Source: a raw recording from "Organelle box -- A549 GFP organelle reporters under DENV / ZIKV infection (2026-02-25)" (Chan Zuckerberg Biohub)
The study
Live A549 human lung adenocarcinoma cells, each well carrying one GFP-tagged organelle marker, were imaged in 3D every 6 hours on a spinning-disk confocal in two uninfected wells, a Dengue-infected well and a Zika-infected well. The collection follows organelles over time with and without infection; this recording was not picked for what it shows and may be uneventful.

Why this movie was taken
It is one uninfected control field, well A5. Left panel: GFP-tagged GOLGA2, a Golgi apparatus marker, as a maximum projection that may not span the whole cell depth, reduced in size, at gamma 0.7 with fixed contrast; the brightest parts can saturate. Only a minority of cells on this plate appear to carry the tag. Right panel: label-free phase of the same field, one plane, reconstructed from brightfield. Scale 0.352 µm per pixel. There are only 4 frames, at 0, 6, 12 and 18 h after the first frame, so cells can move, divide or detach unseen between them. No correction for bleaching, drift or focus was added. Nucleus and membrane predictions are not shown.

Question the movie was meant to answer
In cells given no virus, what do the Golgi marker's distribution and the cells' number, shape and position look like over 18 h, as a baseline for the infected wells?

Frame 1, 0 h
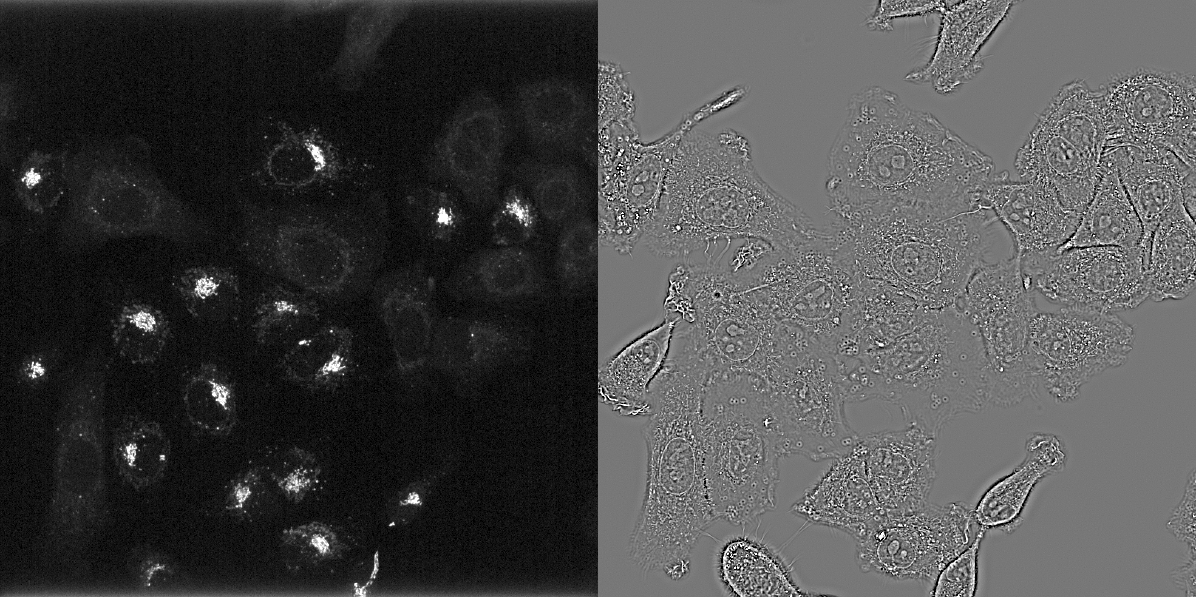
These A549 lung carcinoma cells are in interphase secretory order, each tagged cell keeping its Golgi gathered at one side of the nucleus. GOLGA2 (GM130) is a coiled-coil matrix protein on the cis-Golgi face, where it helps tether vesicles arriving from the ER and supports the linking of stacks into a ribbon. In other mammalian cells, dynein carries Golgi membranes along microtubules toward the centrosome, and mitotic kinases disperse them at division. Dengue and Zika replicate on ER membranes and send their virions out through the Golgi, so this virus-free field shows how much Golgi shape and cell behaviour vary on their own.

About seventeen cells carry bright GOLGA2, mostly as a compact, granular juxtanuclear cluster roughly 6–12 µm long, with scattered puncta and a faint perinuclear haze that may be peripheral Golgi elements, ER-exit-site-associated carriers or unbound protein. Two have a smaller separate patch across the nucleus, so some discontinuity already exists without virus. Neighbours with only a dim cytoplasmic glow probably lack the tag, leaving mainly autofluorescence.

The cells form a subconfluent, spread sheet covering about 70% of the field. Narrower, thicker cells sit at its margins beside bare substrate. Two slender ones in a chain carry the tag, and in one the Golgi is drawn into a thin strand about 13 µm long, so cell shape alone can stretch the organelle. One weakly fluorescent cell in the most crowded group appears to hold two abutting nuclei. No tagged cell shows a clearly mitotic, dispersed Golgi.

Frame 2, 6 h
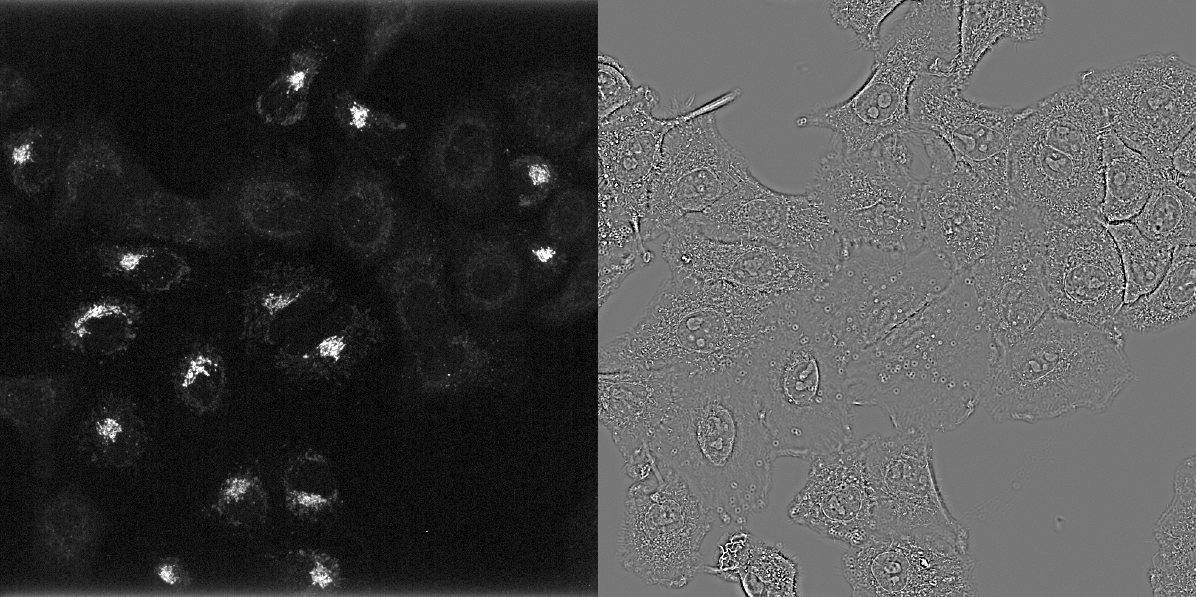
The Golgi stays a juxtanuclear organelle but is remodelled from cell to cell. About fifteen cells still carry bright GOLGA2. Some keep a tight cluster, while in the left-central group one that was compact, about 11 µm long, now stretches around the nucleus as a crescent of about 22 µm, and a neighbour has a looser, branching form. In other cells, RPE1, the ribbon spreads along the nuclear envelope from S phase into G2 (PMC7290758), so this crescent may mark cell-cycle stage; a change of cell shape is the alternative. In the central pair, one Golgi is more drawn out, and the other's separate patch has shrunk to a small spot beside the enlarged main mass, probably by partial rejoining. Crescents and patches alone would therefore not indicate infection.

The sheet also rearranges, its cover rising from about 70% to 76% of the field. Cells now bridge the upper gap to the once-separate group, while the slender tagged cells near the lower right margin are gone, by migration or detachment. Two tagged cells lie side by side near the top where one was. Neither Golgi is halved, and one nucleus keeps the earlier cell's paired round nucleoli, so this is more likely one cell shifting and another moving in than a division. Two dim cells occupy the upper left in place of one; there division and movement cannot be told apart. The cell with two abutting nuclei is unchanged. No tagged cell shows a mitotic Golgi.

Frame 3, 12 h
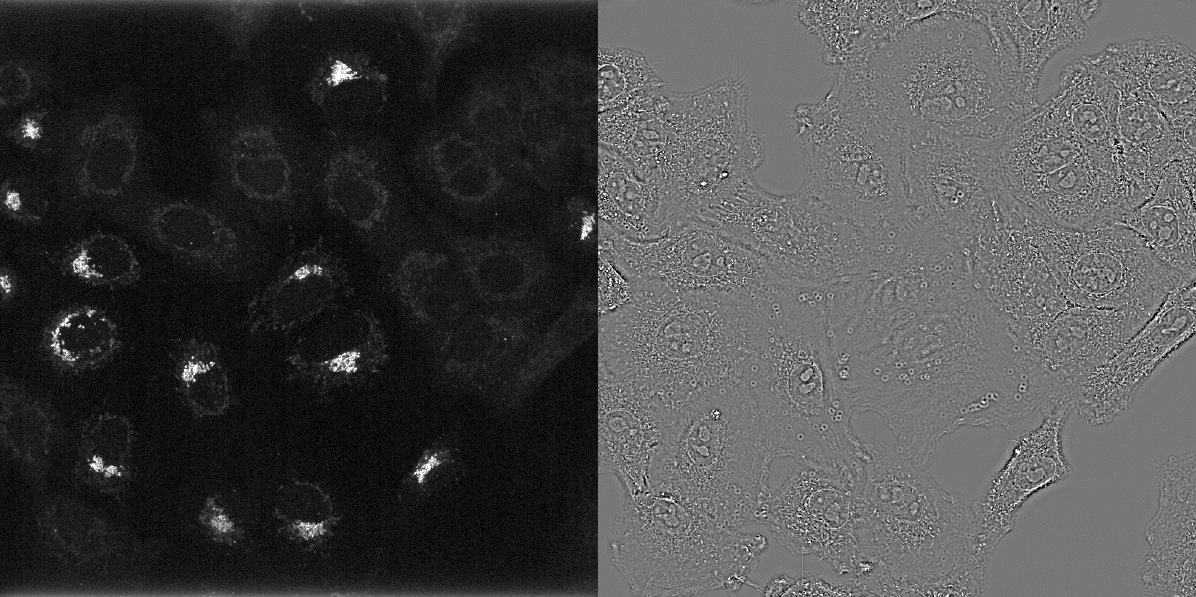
The Golgi of one untreated cell spreads around its nucleus while most neighbours hold a one-sided cluster. In the left-central cell, the 6 h crescent is now a broken arc around more than half of the nuclear rim, with separate GOLGA2 puncta, some over the nucleus in projection. The organelle has thus gone from cluster to crescent to open arc over successive frames. In RPE1 cells the ribbon extends this way through S phase until it largely encircles the nucleus in G2 (PMC7290758), so this cell is probably approaching division; a change of shape or early stress is the alternative. The nucleus is still outlined, so this is not mitotic dispersal. The branching Golgi just below is only slightly shorter and keeps a side arm. In the central pair one Golgi remains a compact cap and the other a thin band about 11 µm long, so remodelling is asynchronous across neighbours.

The sheet closes much of its bare space, cover rising from about 76% to 87%, the largest gain so far. About fourteen bright cells remain, some newly at the edges. One tagged cell now occupies the upper site where two lay; the other has moved off or been lost. An elongated tagged cell now bridges the gap at the lower right, its tips reaching the sheet at both ends and its Golgi, about 12 µm long, aligned with its long axis, probably a migrant. Clearer nuclear outlines in dim cells may partly reflect focus.

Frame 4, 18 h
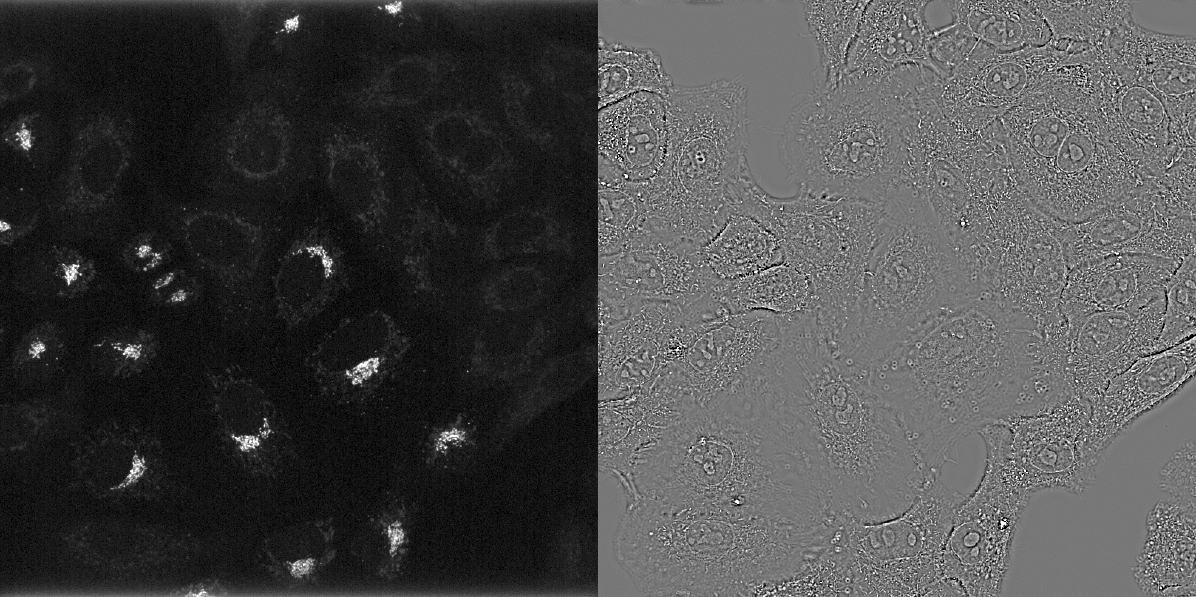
A tagged cell has probably divided in this interval. Left of centre, two small, dense cells now lie side by side where none was at 12 h, each with two GOLGA2 clusters, one near the shared border and a larger one on the far side. In other mammalian cells the Golgi re-forms after mitosis as such unequal "twins", the smaller near the intercellular bridge and later joining the larger beside the centrosome (PMC6713163, PMC4679863), so these are probably late-telophase or early-G1 daughters.

The broken perinuclear arc has gone. Two tagged cells with compact or short-tailed Golgis of about 25 and 36 µm² now meet where the arc cell lay, against about 77 µm² in the arc, so they could be its daughters, already past the twin stage. Alternatively the twin-bearing pair came from it, or its ribbon regathered and a neighbour moved in. Three tagged cells in this group have become five, so besides the twin-bearing pair there was either a second division or an arrival from the edge; six hours leaves this open. About seventeen bright Golgis are now in view, some having entered at the edges.

The upper central cell's Golgi lengthens from about 12 to 15 µm into a crescent while its partner's stays compact. The lower-right migrant now joins the sheet along a broad front beside another newly arrived tagged cell; its Golgi is still about 12 µm long, only slightly wider. Cover rises slowly now, to about 90%. Without virus, Golgi shape thus varies with division and movement.

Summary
These A549 cells keep GOLGA2, a cis-Golgi tethering protein, in a gathered organelle beside the nucleus and continually reshape it. In other mammalian cells, dynein draws Golgi membranes toward the centrosome while tethers help link stacks into a ribbon; shape change and the cell cycle perturb that balance.

At 0 h most tagged cells held a compact cluster, two with a separate patch, and one slender cell had its Golgi drawn into a strand. By 6 h one Golgi had become a crescent and another was looser, and the sheet had bridged its upper gap. At 12 h the crescent had opened into a broken perinuclear arc while neighbours kept one-sided Golgis, so remodelling was asynchronous. At 18 h two small, dense neighbouring cells each held two clusters, probably as daughters just after mitosis, and the arc was gone. Meanwhile, cells spread, migrated and covered more substrate. A lower-right migrant, bridging bare substrate by its tips at 12 h, joined the sheet along a broad front by 18 h, its Golgi length unchanged.

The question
Partly answered. All four frames show juxtanuclear GOLGA2 as the prevailing state without virus, with crescents (6 and 18 h), one broken arc (12 h) and probable post-mitotic twins (18 h). Bright Golgis numbered roughly seventeen, fifteen, fourteen and seventeen, but traffic across the edges means these are not growth or survival rates. Cells flattened, moved and raised their cover from about 70 to 76, 87 and 90% of the field, most between 6 and 12 h. Six-hour gaps hide division and detachment and break some identities. One field cannot set the frequency of each Golgi shape, and projection and focus limit fragment counts. Two other uninfected fields of this dataset widen the range, with spotted Golgis (including a rounded, probably post-mitotic pair) and perinuclear crescents or rings. Infected wells must exceed this variability.

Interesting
1. One Golgi went from cluster (0 h) to crescent (6 h) to broken arc (12 h), the order described in RPE1 cells passing from G1 through S to G2 (PMC7290758). By 18 h it was gone and either the twin-bearing pair or the two cells meeting at its former place could be its daughters. G2 spreading before division is favoured with moderate confidence; reversible ribbon opening remains possible, and parentage is low confidence. Imaging every 5–10 min with a FUCCI cell-cycle reporter would separate these; photobleaching would test ribbon continuity.

2. The two central tagged cells keep their Golgis on roughly opposite, outward sides throughout, most clearly at 12 h. They may be sisters with mirrored polarity, or neighbours orienting away from their contact. The arrangement is moderately certain, its cause low. Lineage tracking, a centrosome marker and E-cadherin disruption would test it.

3. A weakly fluorescent upper-right cell appears to contain two abutting nuclei in all four frames, separated only by a thin line, within one shared cytoplasm. The condition therefore predates filming and was stable for 18 h; earlier failed cytokinesis or fusion could explain it, as could a tightly apposed pair or a lobed nucleus. Confidence that it is binucleate is moderate. Another uninfected field holds a similar tagged cell whose Golgi sits beside the cleft between two nuclei. Membrane and DNA labels in 3D would decide.

